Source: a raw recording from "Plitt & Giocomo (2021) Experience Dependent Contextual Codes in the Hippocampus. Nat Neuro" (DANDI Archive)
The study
Head-fixed mice ran virtual linear tracks whose appearance was blended between two extremes (morph 0 and 1) during two-photon imaging of hippocampal CA1. Groups differed in which morphs they saw in training; the collection was made to ask how prior experience shapes CA1 representations of position and context.

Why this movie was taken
One routine excerpt, not chosen for its content. Awake male mouse R1 (CaMKII-cre hemizygous), Rare morph group, trained largely on the extremes. GCaMP6f in excitatory neurons of the pyramidal layer (AAV-PHP.eB-EF1a-DIO-GCaMP6f) brightens as calcium rises. Left: fluorescence. Right: same field, rise above each pixel's clip median divided by local noise; fine speckle is noise. Clip 0-44.95 s, 140 frames, about 0.32 s apart; 5 raw frames averaged, 2x2 binned, rigidly aligned, smoothed over neighbouring frames, so brief events are blurred. Activity present through most of the clip is weakened at right. Scale unknown; picture may be rotated or mirrored. Lap 34 (morph 0.5) 2.8-16.2 s, lap 35 (morph 0) 18.4-32.7 s, lap 36 (morph 1) from 44.1 s; otherwise between laps. Reward 10.3 s (314 cm); licking 9.6-13.5 s; near standstill about 10-12 s, otherwise mostly running.

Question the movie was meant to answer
Which cells become active, when and where in the field, and does this relate to track position, morph, running or reward?

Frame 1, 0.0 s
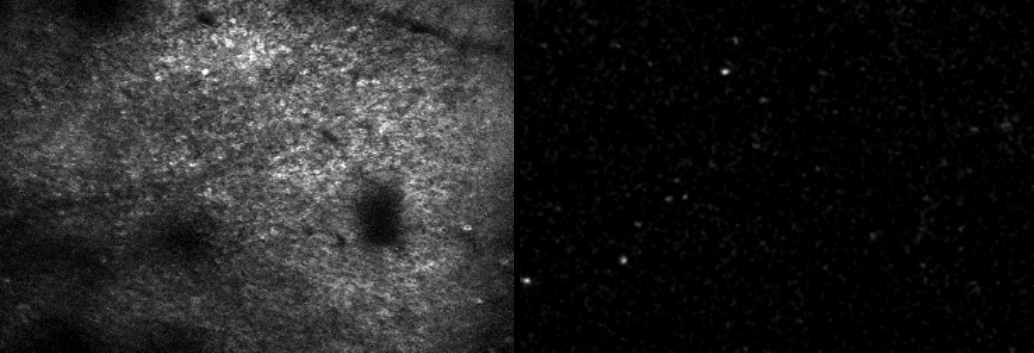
The field is a sheet of tightly packed CA1 pyramidal neurons, whose resting GCaMP6f gives the grainy mosaic. Its dark patches and the dark line along one edge are probably blood vessels or their shadows, with uneven labelling or depth also contributing. These neurons receive input from CA3 and entorhinal cortex. From other work, many act as place cells: each stays nearly silent until the animal reaches its place field, then fires a burst that opens calcium channels and brightens the indicator, which fades over several hundred milliseconds. Neighbouring cells usually need not share a field, so activity should be scattered. The experiment asks whether these cells treat a blended track as one of the two familiar extremes or as something between, given this mouse's mostly extreme-morph training.

Now the mouse is between laps, before the morph 0.5 track begins, and the population is sparsely active. Only about three compact, soma-sized spots stand clearly above their own medians, far apart, with several weaker candidates near the noise. In the close-up, a faint thread of signal could be a dendrite, a vessel edge shifting slightly, or chance speckle. Without a track position, these few cells cannot yet be called place-tuned; they may reflect spontaneous firing or calcium decaying from earlier activity.

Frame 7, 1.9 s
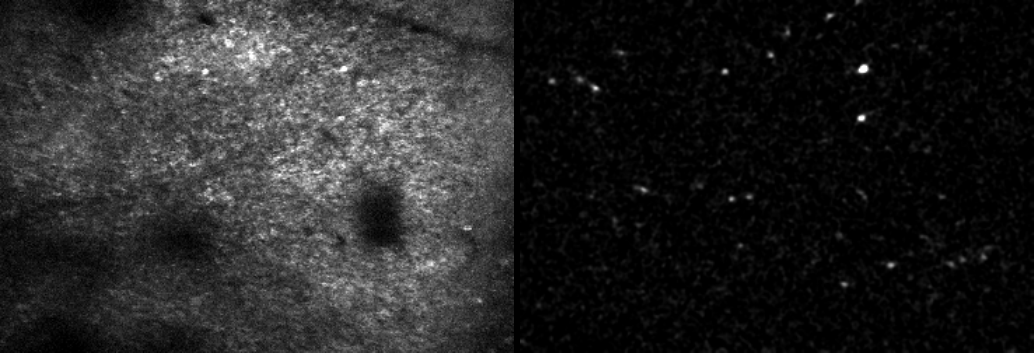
Activity passes from one small set of CA1 neurons to another while the mouse is still between laps. The cell at the edge of the field fades within about half a second, as expected for calcium being cleared after earlier firing. A second starting cell instead brightens abruptly near 0.6 s, stays high for about a second and drops by 1.9 s, so it probably fired a fresh burst. The third fades after about 1 s. Near 1.6 s two previously quiet neurons rise together and strengthen by 1.9 s, bright enough to stand out in the raw fluorescence as well.

This turnover could reflect cells tuned to successive moments or distances between laps, or unrelated spontaneous bursts; one pass cannot separate these. Morph 0.5 has not yet begun, so none of it can be assigned to that track. Fainter, partly elongated signals at 1.9 s may be weakly active cells or processes, but slight tissue movement could also produce them.

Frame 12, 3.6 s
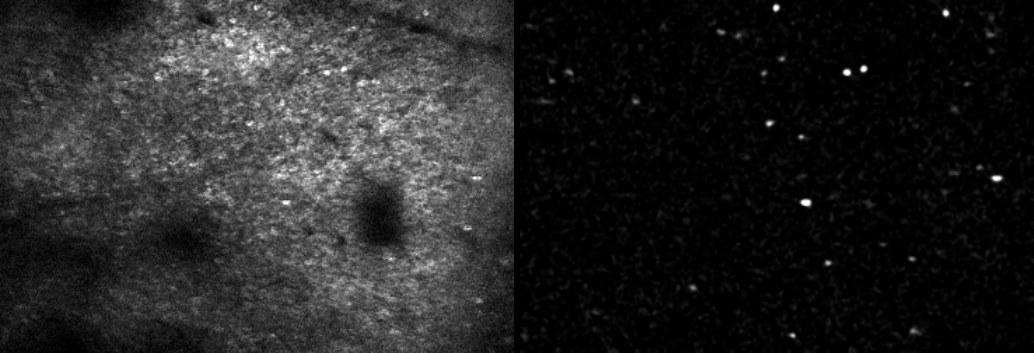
The active set of CA1 neurons turns over as the mouse enters the morph 0.5 track at 2.8 s. The two cells that rose together earlier now separate: one is gone by 2.6 s, while the other stays bright until about 3.2 s before weakening, so it probably kept firing longer. Its close neighbour brightens from 2.3 s, later than it did, so these are probably two cells with overlapping activity. A distant cell also rises at 2.3 s, peaks around 2.6-2.9 s and has nearly faded by 3.6 s. All these began before the track, so they cannot be responses to entering it.

A second group is barely visible at 2.9 s and strong by 3.2 s: one mid-field cell, one near the side and one at the edge, with two more standing out at 3.6 s. Their timing and scatter suit place cells with fields near the track start, but a response to scene onset, running or chance bursts would look the same. Lap 35, in morph 0, will offer a first comparison.

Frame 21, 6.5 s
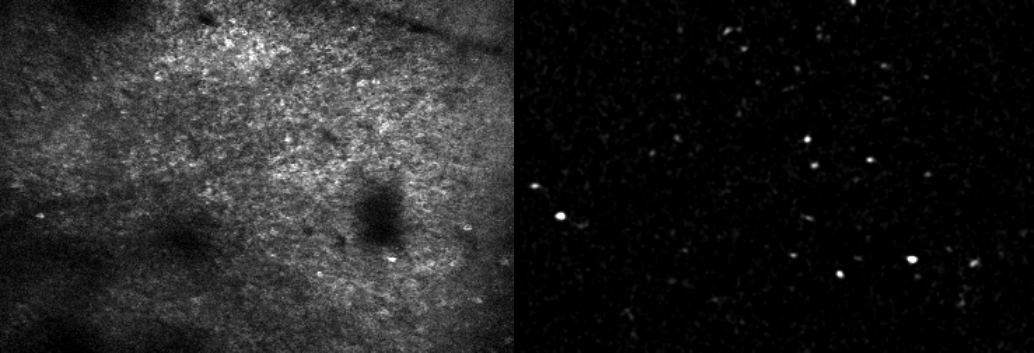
CA1 activity passes through several mostly different sets of neurons as the mouse runs through the first part of the morph 0.5 track. The start-of-track group fades between 3.6 and 4.5 s. Two neighbouring cells follow: one is strong by 3.9 s and weakening by 5.2 s, the other joins at 4.5 s and outlasts it. Another cell peaks around 5.5-5.8 s and is gone by 6.5 s, while two near the side peak around 5.2-5.5 s. By 6.5 s three widely separated neurons are newly bright, two of them plain in the raw fluorescence.

This relay, with most cells lit for roughly a second or less, is what successive place fields would produce. The mouse goes from 46 to 160 cm between 4 and 6 s, about 57 cm/s, so a second's activity can span half a metre, including indicator decay. Elapsed time and distance rise together here, and chance bursts remain possible; repetition at matching positions in lap 35 would favour place, though a different set could reflect morph 0.

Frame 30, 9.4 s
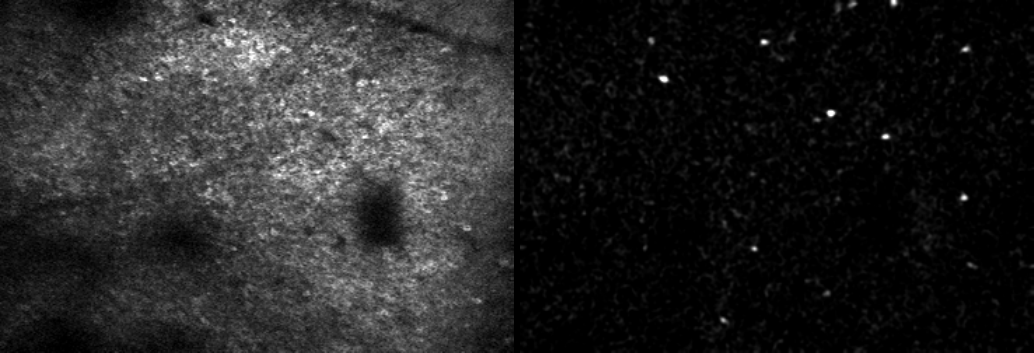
CA1 activity keeps moving through scattered neurons as the mouse runs the stretch before the reward. Most cells bright at 6.5 s are weak or gone by 7.1 s, but one near the side stays bright until 7.8 s and is gone by 8.4 s. Lasting at least 1.3 s, it probably fired repeatedly or across a wider field, so the earlier "second or less" does not fit every cell. A cell elsewhere peaks around 7.1-7.4 s and fades by 7.8 s. By 8.4 s a different neuron is strong in raw fluorescence too, and it is weakening at 9.4 s as another, clear by 9.1 s, remains bright and two more stand out.

Licking starts only at 9.6 s and reward comes at 10.3 s, so neither can cause this activity. The latest cells could encode late-track position or reward approach. Their silence or persistence during the coming standstill will help separate place from time, but neighbouring active cells again show no obvious spatial clustering by field.

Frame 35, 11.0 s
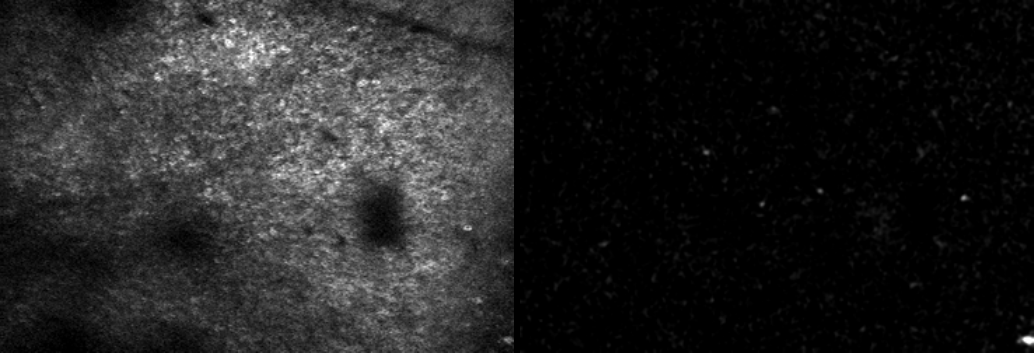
CA1 falls nearly silent as the mouse slows to collect its reward, with one late exception. Most late-run cells fade between 9.4 and 10.0 s, one mid-field cell more slowly. A neuron near the side, already active at 9.4 s, strengthens sharply by 9.7 s, is plain in raw fluorescence, stays strong to 10.3 s, then fades. Another appears at 10.0 s and is almost gone by 11.0 s. Both precede reward, so neither began as a response to it; reward-zone position, anticipation, slowing or, for the later cell, licking could drive them.

The mouse holds at about 310 cm, so cells coding position alone might have stayed active. In other work, place firing weakens at rest, so their fading fits reduced firing followed by calcium clearance; the standstill therefore separates place from time less cleanly than I suggested. Brief rest bursts could be missed here. The exception is a soma at the edge of the field, faintly visible earlier, which starts to brighten around 10.3-10.7 s and climbs. The surrounding tissue holds still, so it is probably an active cell recruited by reward or stopping, though one event cannot show which.

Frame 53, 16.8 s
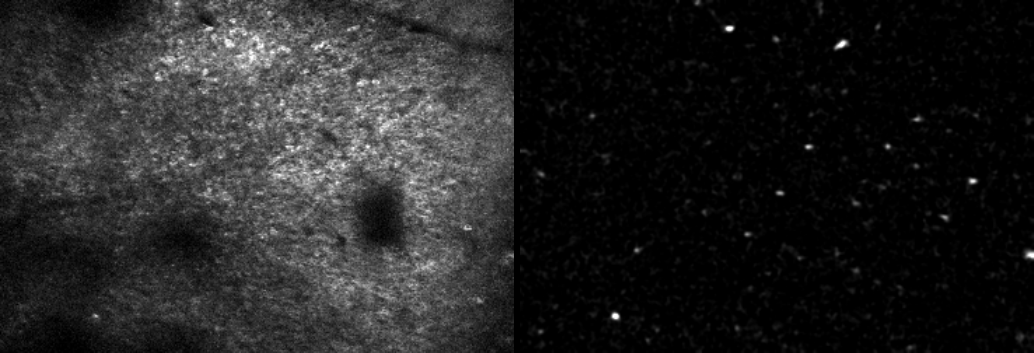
CA1 stays almost silent through the standstill, then resumes its relay of active cells around the time the mouse moves off. At 12.0 and 12.9 s almost no soma stands out except the edge cell, although licking continues to 13.5 s, so licking and reward consumption do not visibly recruit many cells here. By 13.9 s several scattered neurons are bright, including two neighbours near the side that are only traces at 14.9 s. A mostly different set follows, with several cells close together in the brightest part of the layer, perhaps by chance, and it too is largely replaced by 15.8 s.

The first cells return near 13.6 s, while the mouse is still at about 319 cm at 14 s and then averages 64 cm/s, so whether firing or movement restarts first is unresolved. The return probably reflects the running-associated network state, in which place inputs drive bursts, with new cells for the track's last stretch. The cells bright at 16.8 s may have started before or after the lap ended at 16.2 s. The edge cell peaks near 12 s and is back to baseline by about 13.3 s; another flares at a different edge from 14.9 s, peaks at 15.5 s and fades over a second. Both rise and decay like calcium transients, favouring active cells over shifting tissue.

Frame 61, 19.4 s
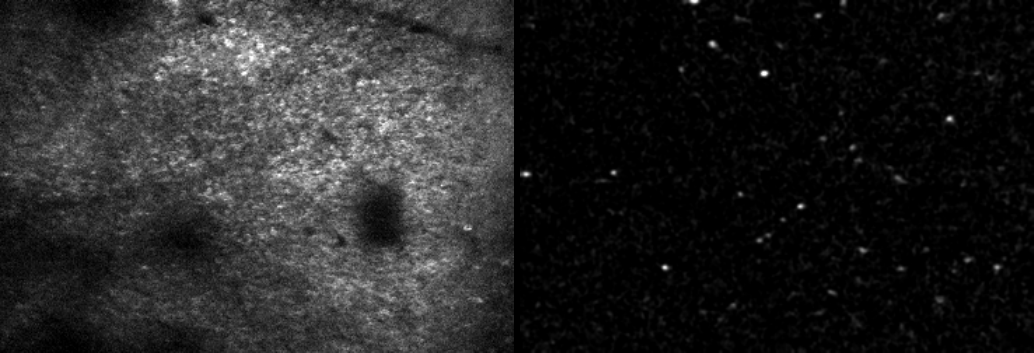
CA1 keeps handing activity from cell to cell while the mouse runs between laps, and the active set turns over as the morph 0 track begins at 18.4 s. Most cells bright at 16.8 s fade over the next second, one slowly enough to remain visible at 18.1 s. A mid-field cell peaks at 17.1 s, and another rises from there to dominate at 17.8-18.1 s, plain in raw fluorescence, with a short adjoining signal that may be a proximal dendrite or a neighbour. Track position cannot explain these, so running, time or distance since the lap's end, or spontaneous bursts remain possible.

One cell strong at 18.4 s was already faint at 18.1 s, so it probably began before the track. In a close pair, one is bright until 18.4 s and its neighbour takes over by 19.1 s. By then several other scattered cells are newly bright, two persisting to 19.4 s, as place fields near the start would produce. They are almost entirely different from lap 34's start-of-track group, whose strongest members stay at or near baseline now; one cell strong here was weakly active at the same stage of lap 34. Fields that depend on morph would produce this switch, though lap-to-lap variation could too.

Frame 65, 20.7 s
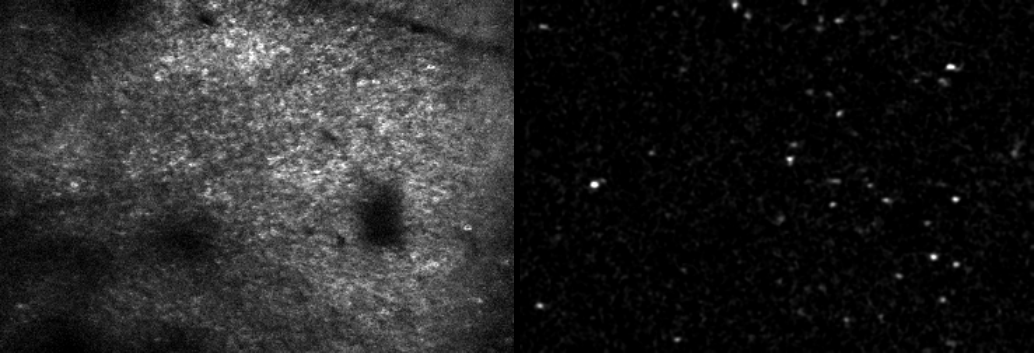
CA1 continues its relay as the mouse runs the early part of the morph 0 track, replacing most of the start-of-lap set within about a second. Of the cells bright at 19.4 s, one is gone by 19.7 s, while another toward the side fades gradually until about 20.4 s, as expected once firing stops and calcium is cleared. Two adjoining spots near the opposite side emerge at 19.7 s and are strong by 20.0 s; only one dominates at 20.7 s, plain in raw fluorescence. Their separate time courses suggest neighbouring neurons with overlapping bursts rather than one soma and its dendrite. A mid-field cell meanwhile climbs from 19.7 s, holds through 20.4 s and weakens.

By 20.7 s several scattered cells are newly bright, one also plain in raw fluorescence. Successive place fields would produce this sequence, but time since lap onset and chance bursts still would too. Lap 34 also had a neighbouring pair at a similar delay, but it lay in a different part of the layer, so these are different cells. The early track is thus represented by largely different neurons on the two laps.

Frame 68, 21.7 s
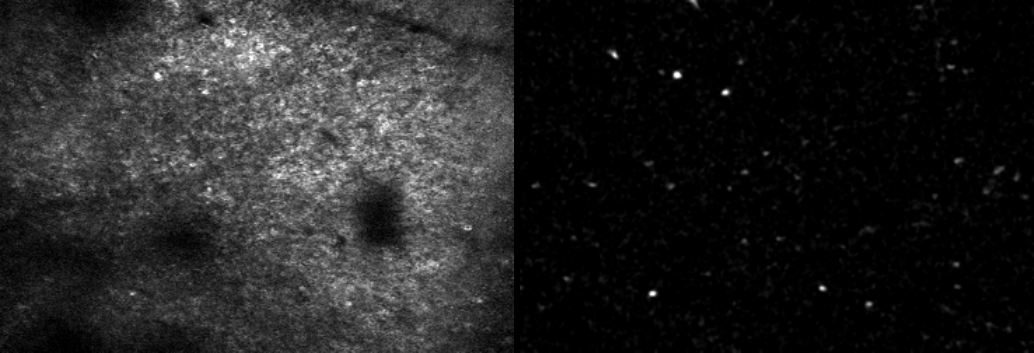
CA1 hands activity to a smaller, mostly new set of neurons as the mouse runs on through the early morph 0 track. Several scattered cells bright at 20.7 s, including the mid-field one and the survivor of the earlier neighbouring pair, are weak or gone by 21.3 s, as expected when firing stops and calcium is cleared. One cell on the far side outlasts them, staying strong until 21.3 s and then dropping to a trace by 21.7 s, so it probably kept firing longer.

The new cells start at staggered times. One rises at 21.0 s, is plain in raw fluorescence and stays bright. Two flanking it join by 21.3 s, as does a distant cell that strengthens by 21.7 s. Overlapping place fields would produce this staggering, though elapsed time and chance bursts would too. The three lie several cell widths apart, and one such grouping is weak evidence for clustering. The elongated flanking signal could be a soma with its proximal dendrite.

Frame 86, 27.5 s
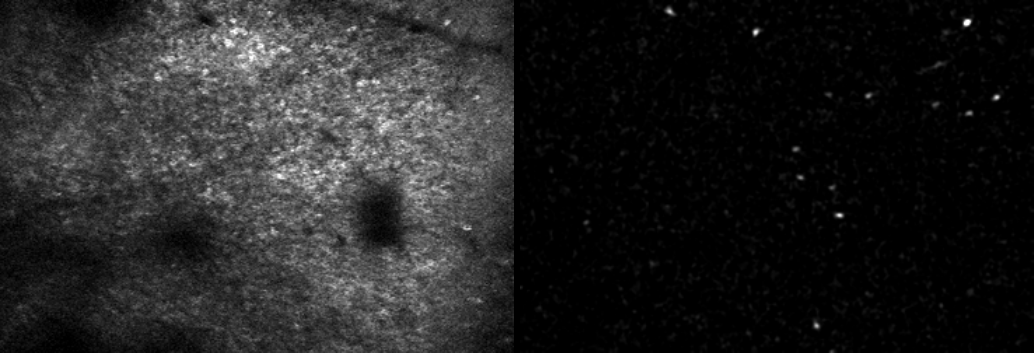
CA1 keeps handing activity between small, mostly new sets of neurons as the mouse runs, ever more slowly, through the middle of the morph 0 track. Most cells bright at 21.7 s are gone by 22.6 s, but one weak then has strengthened. A scattered group, one cell plain in raw fluorescence, peaks near 22.6 s and gives way by 23.6 s to another that includes three close neighbours near the side. One neighbour is only a trace by 24.6 s while two fade more slowly, so their bursts overlapped without matching. Different cells follow near 25.5 and 26.5 s, one of them persisting, dimmer, to 27.5 s, when several others are newly bright.

Two cells active at 25.2-26.2 s, when the mouse is near 283-303 cm, also fired at about 266-292 cm in lap 34. That is what place fields shared by the two morphs would do, although so few matches could be chance. About 9 s into lap 34 CA1 was nearly silent during the standstill; here speed falls to 21-23 cm/s without a stop, and CA1 stays active, so elapsed time alone does not impose silence. Running probably helps sustain the relay, though morph also differs. The faint thread at 27.5 s may be a dendrite.

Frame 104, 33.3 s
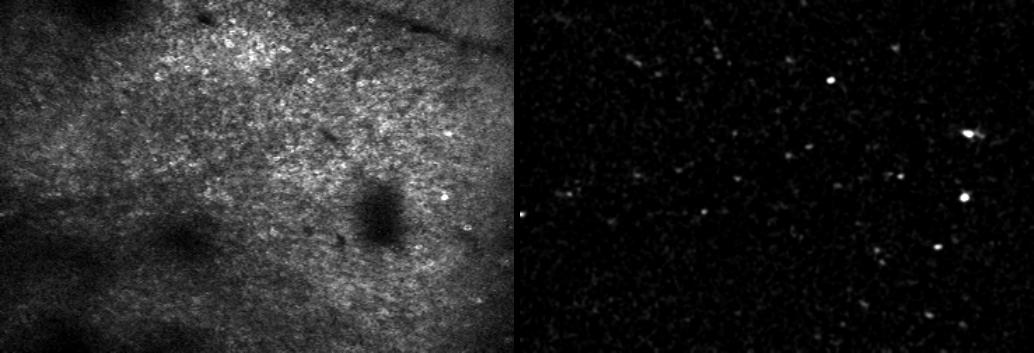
CA1 keeps running its relay through the last part of the morph 0 track and across the lap end at 32.7 s, with a brief lull on the way. At 28.5 s only dim cells remain. Beside the vessel line, a cell bright at 27.5 s has gone while a close neighbour starts to rise, and that neighbour is strong by 29.4 s alongside a mid-field cell plain in raw fluorescence. Three widely separated cells replace them at 30.4 s; one is still visible, dimmer, at 31.4 s, when about eight others are active. One of the three fires at about 390-424 cm and had fired at 416-437 cm in lap 34; another cell near 28.8 s repeats its lap 34 position, about 365 cm. They are candidates for fields shared by both morphs, against a majority that differ. No silence like lap 34's reward stop appears, fitting running that slows to 17-29 cm/s without stopping and no listed reward.

By 33.3 s most of these are gone and new cells dominate, two near the side very strong, one with a short extension that may be a proximal dendrite. They could encode track exit or between-lap running, but the other is at the same site as the cell that was strong just before lap 34's reward, so exit alone is unlikely to define it.

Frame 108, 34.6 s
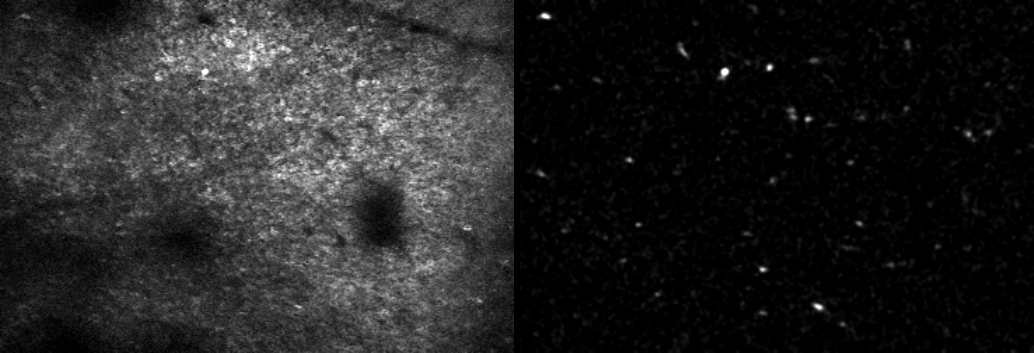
CA1 replaces its lap-end group with a new scattered set while the mouse runs between laps. The four strongest cells at 33.3 s hold through 33.6 s, then dim at overlapping times: the two compact ones at the side and the one below them are nearly gone by 34.3-34.6 s, while the cell with the short extension fades more slowly. This decline over about a second, while the mouse keeps running at about 50 cm/s, fits firing that stopped near 33.6 s followed by calcium clearance. It weakens my suggestion that they simply signal between-lap running; a brief response near track exit fits better, though chance bursts remain possible.

Their successors start at staggered times. One near a corner is a trace at 33.6 s and strong by 34.0 s, a mid-field cell peaks around 34.0-34.3 s, and a cell in the brightest part of the layer climbs from 34.3 s and is plain in raw fluorescence at 34.6 s. That last cell sits where one fired between laps at 0.6-1.6 s, and it stayed quiet through both laps, so it may be tied to being off the track. With no track position, time or distance since exit could order the others. The brief elongated signals may be processes or slight tissue movement.

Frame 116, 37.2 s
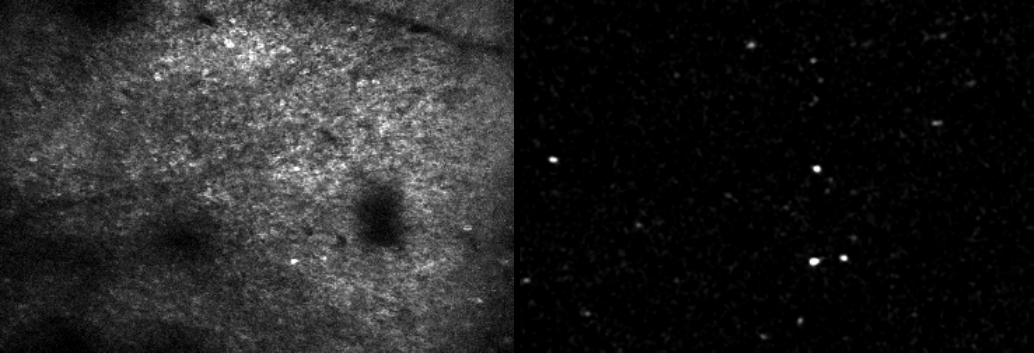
CA1 keeps passing activity between small sets of neurons 4.5 s after the morph 0 track ended, well beyond the earlier between-lap gap of about 2 s. The corner cell is gone by 34.9 s, while the one in the brightest part of the layer stays strong then and is dim by 35.6 s. Two cells toward the vessel line take over, one rising at 34.9 s and the other by 35.6 s; both fade between 35.9 and 36.9 s. Their successors again start separately: one low in the field is strong by 36.2 s and still bright at 37.2 s, while its close neighbour is weak at 36.9 s, then flares and becomes plain in raw fluorescence.

Track position cannot drive this order. In other work CA1 can generate sequences tracking elapsed time or distance run, but one pass cannot separate that from chance bursts. The elongated signal rises and fades like a calcium transient while nearby somata hold position, favouring a process or obliquely cut cell over movement.

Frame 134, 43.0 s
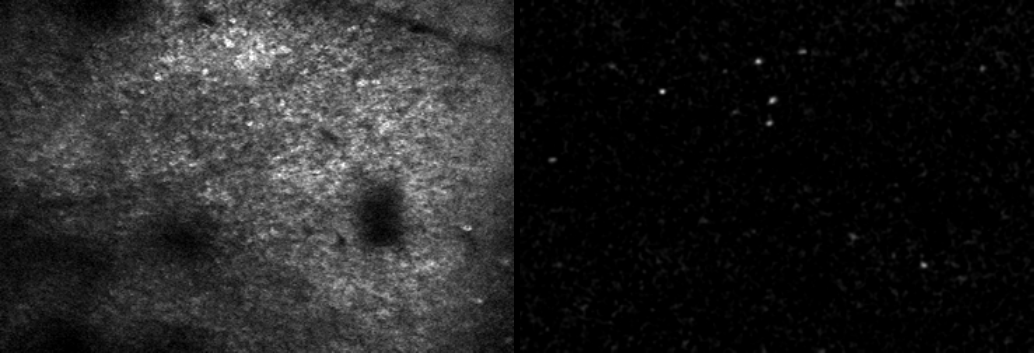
CA1 keeps its between-lap relay going for another six seconds, then thins to a few mostly weak cells shortly before the morph 1 track. Of the low pair, the earlier cell is a trace by 38.2 s. Its neighbour is still very strong and only a trace by 40.1 s, so it probably fired repeatedly. A distant cell plain in raw fluorescence at 38.2 s is gone by 39.1 s, when about ten scattered cells appear, including three close together. Only a few persist to 40.1 s. A cell in the brightest part of the layer then stays bright across 41.1 and 42.0 s: it is the one that fired between laps near 1.0 and 34.9 s, so it marks the off-track state repeatedly rather than one moment.

Two other sites return within this gap: the strongest at 39.1 s is absent at 41.1 s and moderate by 43.0 s, and a side cell bright at 37.2 s is a trace at 39.1 s, then visible again from 42.0 s. A strict single sequence through the gap therefore looks unlikely, favouring intermittent bursts. Stopping cannot explain the thinning, because the mouse still averages 37-47 cm/s; weaker drive without track cues is one possibility.

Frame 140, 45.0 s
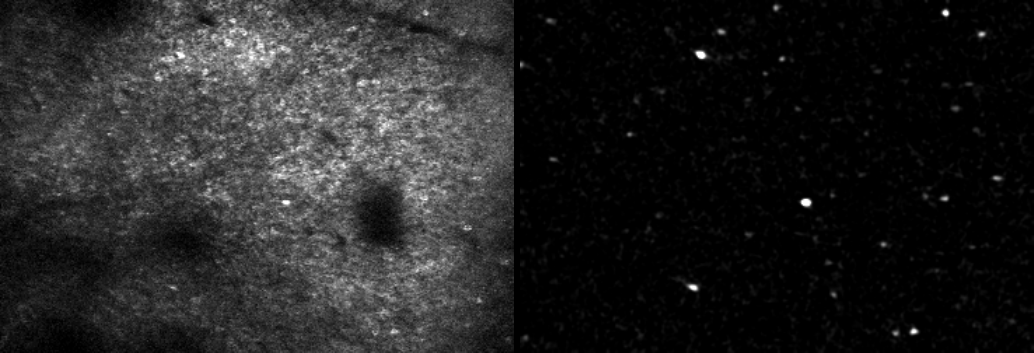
CA1 ends its between-lap lull by re-activating, around the morph 1 track onset at 44.1 s, much of the set that opened the morph 0.5 lap. A few cells lead: one strengthens by 43.3 s, and a side cell flares at 43.7 s, plain in raw fluorescence, then is a trace by 44.6 s. Both precede the track, so its scene cannot have started them. A mid-field cell beside the large dark patch is weak at 44.0 s and very strong from 44.3 s, with one near the vessel line following closely; frame smoothing leaves their start relative to onset uncertain. Two more, one in the brightest part of the layer and one low in the field, become strong only at 44.6 s.

Eleven of the fourteen sites most active by now also fired within two seconds of lap 34's start, where about one would be expected by chance, and the earlier and later members keep their order. Only two were active at the start of lap 35. The repeat rules out unrelated bursts for this group and fits place fields near the track start, although a response to the scene appearing would repeat too. Since the morph 0 lap recruited other cells, CA1 probably treats this morph 0.5 start more like morph 1 than morph 0. Each morph was run once and only 0.9 s of this one is seen.

